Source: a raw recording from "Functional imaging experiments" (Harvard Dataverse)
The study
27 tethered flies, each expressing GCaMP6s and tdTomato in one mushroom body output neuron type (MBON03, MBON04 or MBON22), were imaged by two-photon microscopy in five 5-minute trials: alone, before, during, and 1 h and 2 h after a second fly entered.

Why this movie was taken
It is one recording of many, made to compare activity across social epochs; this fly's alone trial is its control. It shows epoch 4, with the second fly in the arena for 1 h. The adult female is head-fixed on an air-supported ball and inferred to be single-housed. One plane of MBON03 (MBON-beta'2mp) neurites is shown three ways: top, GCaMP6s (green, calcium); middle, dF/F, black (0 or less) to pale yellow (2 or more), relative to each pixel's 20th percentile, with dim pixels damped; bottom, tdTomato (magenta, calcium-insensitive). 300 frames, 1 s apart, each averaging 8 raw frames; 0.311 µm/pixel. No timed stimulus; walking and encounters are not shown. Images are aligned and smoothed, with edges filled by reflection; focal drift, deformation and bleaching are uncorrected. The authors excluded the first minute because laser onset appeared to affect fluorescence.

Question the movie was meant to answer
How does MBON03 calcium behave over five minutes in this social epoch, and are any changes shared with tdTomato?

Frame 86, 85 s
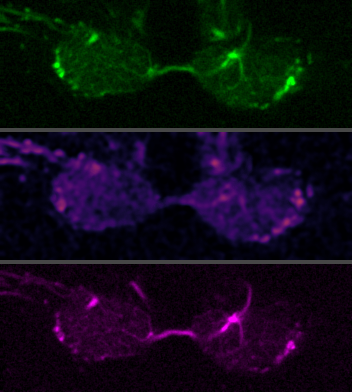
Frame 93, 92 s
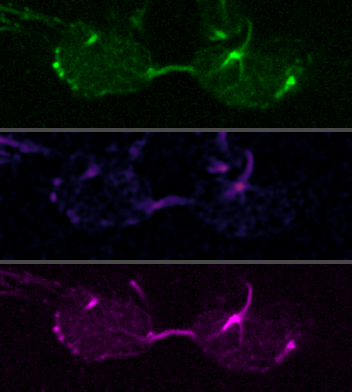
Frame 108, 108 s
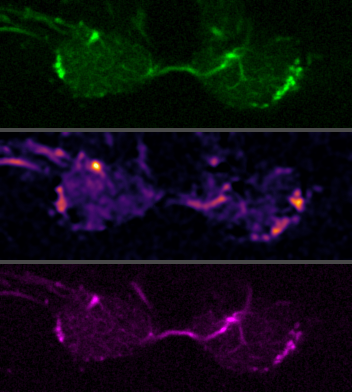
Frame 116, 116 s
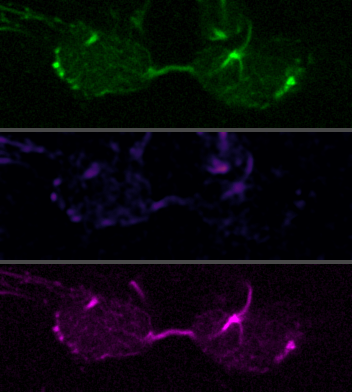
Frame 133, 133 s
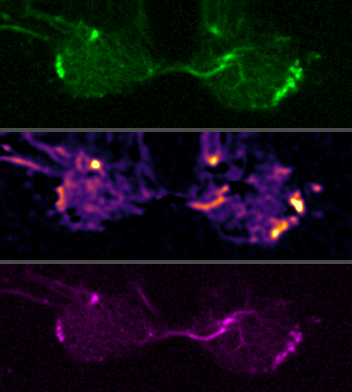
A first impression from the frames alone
A GCaMP6s-visible, tdTomato-poor structure above one arbor fluctuates independently of the MBON03 arbors. Seen in frames: at 206 s this patch has strong dF/F while both meshworks are nearly empty, and at 154 s, with similar tdTomato anatomy, it is weaker. The reverse occurs at 103 and 137 s, when the arbors are filled but the patch is nearly dark or faint. At 85 and 265 s, in planes that look close to that of 137 s, the patch is clearly raised although the meshworks are no brighter than at 137 s. At 301 s it is broad and raised while the forked-branch arbor has partly drained. The notes never treat it as a separate compartment. Inference: it may be MBON03 axon terminals outside the lobe with their own presynaptic control, another driver-line cell with little tdTomato, or non-GCaMP green fluorescence. Because tdTomato is so weak there, focus and edge shifts cannot be ruled out.

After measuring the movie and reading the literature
A green-rich structure beside the imaged neuron
In one fly, a structure beside the neuron meant to be recorded carries the calcium sensor but little of the red marker; in this recording it rises whenever that neuron rises, with partly its own amplitude, and it may be a second, unintended cell, though its identity was not tested.

Two limits come first. The tests that would identify this structure (a z-stack, the reporter insertion sites, a fly without GCaMP) could not be run. And the headline claim, that the patch fluctuates independently of MBON03, came out against at event level: in this movie 10 of 10 patch highs coincide with a meshwork high and none is patch-only.

What is seen is a patch above the right arbor that is far greener than MBON03. Green/red is 5.6-8.3, against about 1 in the meshworks and 0.55 in the adjacent shaft. In haze and strand the little red is what a bleed-through line predicts; in the core about a third is not, so it is marker-poor rather than marker-free. It recurs in all five recordings of this fly, including the one alone.

The reader's contrasts at 206, 103 and 137 s hold as differences of amplitude, while at 86, 179 and 265 s patch and meshes rise together. A private component remains after plane and meshwork calcium are removed: 28% of log variance in the core here, against 2-11% in eight other regions given the same handicap, and 17-57% across the five movies. A stricter model leaves 12-50%. The residual is coherent within the patch and with a small spot across the midline (r 0.62-0.83, five of five movies; map). It also correlates with MBON03's right shaft (0.29-0.68), and in the 2 h movie with the fork (0.52) and negatively with boutons (-0.54), so it is not perfectly clean. The strand is partly driven by plane.

The cause is untested. I favour a second cell of the driver line with GCaMP6s and little tdTomato, at about 0.6. Aso and colleagues showed that MB002B, an MBON-beta'2mp line, labels extra MBONs with some reporter insertions (PMC4273437); whether that line was used here is unknown. MBON03's own terminals fit the complete event overlap but would need a 4-7-fold change of marker ratio within one neuron. Leaky expression, autofluorescence and residual focus are less likely, not excluded.

Frame averaging cannot produce the colour difference, though it hides sub-second timing, and alignment to tdTomato leaves this marker-poor patch without its own depth reference. Patch-only highs are commoner in other recordings (12 of 39 in total, 5 of 8 in 'during'), but with one fly this is no evidence for a social effect. The practical message is modest: a mask covering this patch may mix another signal into 'MBON03' in this fly.

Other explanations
(a) MBON03's own terminals with separate presynaptic control: about 0.22. For: full event overlap in this movie; its axon projects to CRE and SMP on both sides unequally. Against: needs a 4-7-fold change of green/red within one neuron, while likely MBON03 boutons are at about 1.4. A dendrite-biased tdTomato would rescue it; the construct is unknown.
(b) Focus, shift or edge fill as sole cause: about 0.06. Against: persists in plane-matched frames and with 16 components. For: red in the core and haze is itself poorly predicted by plane (SD 0.15, 0.44; dim, and bleed-through adds to it), strand is plane-linked, 2 h core residual is opposite in sign to boutons, and depth cannot be checked inside a marker-poor structure.
(c) Leaky GCaMP in local neuropil or glia: about 0.08, not excluded.
(d) Autofluorescence: about 0.04. Seconds-scale changes to 0.9 dF/F following MBON03 argue against; no GCaMP-free control.

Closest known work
NEAREST: PMC4273437 (Aso 2014, opened), Fig 2 supplement 1 caption: the MBON-beta'2mp line MB002B labels extra MBONs depending on reporter insertion site. Same: a reporter-dependent extra cell near MBON03. Differs: fixed tissue, no calcium, and this study's driver is unknown. Left as new: only that, in one fly, a tdTomato-poor structure has largely shared, partly private calcium.
PMC7877909 (opened): lists MB002B as targeting gamma5beta'2a and beta'2mp; anatomy only.
PMC10945696 (opened): expression, number of labelled MBONs and off-targets depend on the reporter; no calcium traces seen in passages read.
PMC4416108 (opened) and PMC6198041 (opened): beta'2mp and gamma5beta'2a MBONs are related; PMC6198041 finds different changes after extinction. Differ: odour-evoked.
PMC10168698 (opened): brain-wide walking-related activity, a possible source of the sharing; no beta'2 MBON comparison in the passages retrieved.

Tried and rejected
Independence at event level: rejected in this movie (0 of 10 patch-only highs). Purely focal origin: not supported by plane-matched frames, 16 components or equally handicapped control ROIs. 'No tdTomato': withdrawn for the core.
Processing: 8-frame averaging cannot create a green/red difference, but it limits timing to 1 s, so the zero-lag peaks do not exclude sub-second lead or lag. Alignment was on tdTomato, so the patch has little marker of its own to register. Edge fill could affect the strand and upper haze, not the core (y26-42) as readily. The dF/F panel's 20th-percentile baseline was not used; I measured the green panel. The 13-frame gallery or stills over-represent contrasts: the named frames were picked by eye.
In 'during' the red panel was displaced with wrap-around; after a 104-px roll green-red spatial r is 0.84-0.85 in four 60-s blocks and the 7-px ROI offset was confirmed. Its first minute was not used. A check failed on a syntax error.

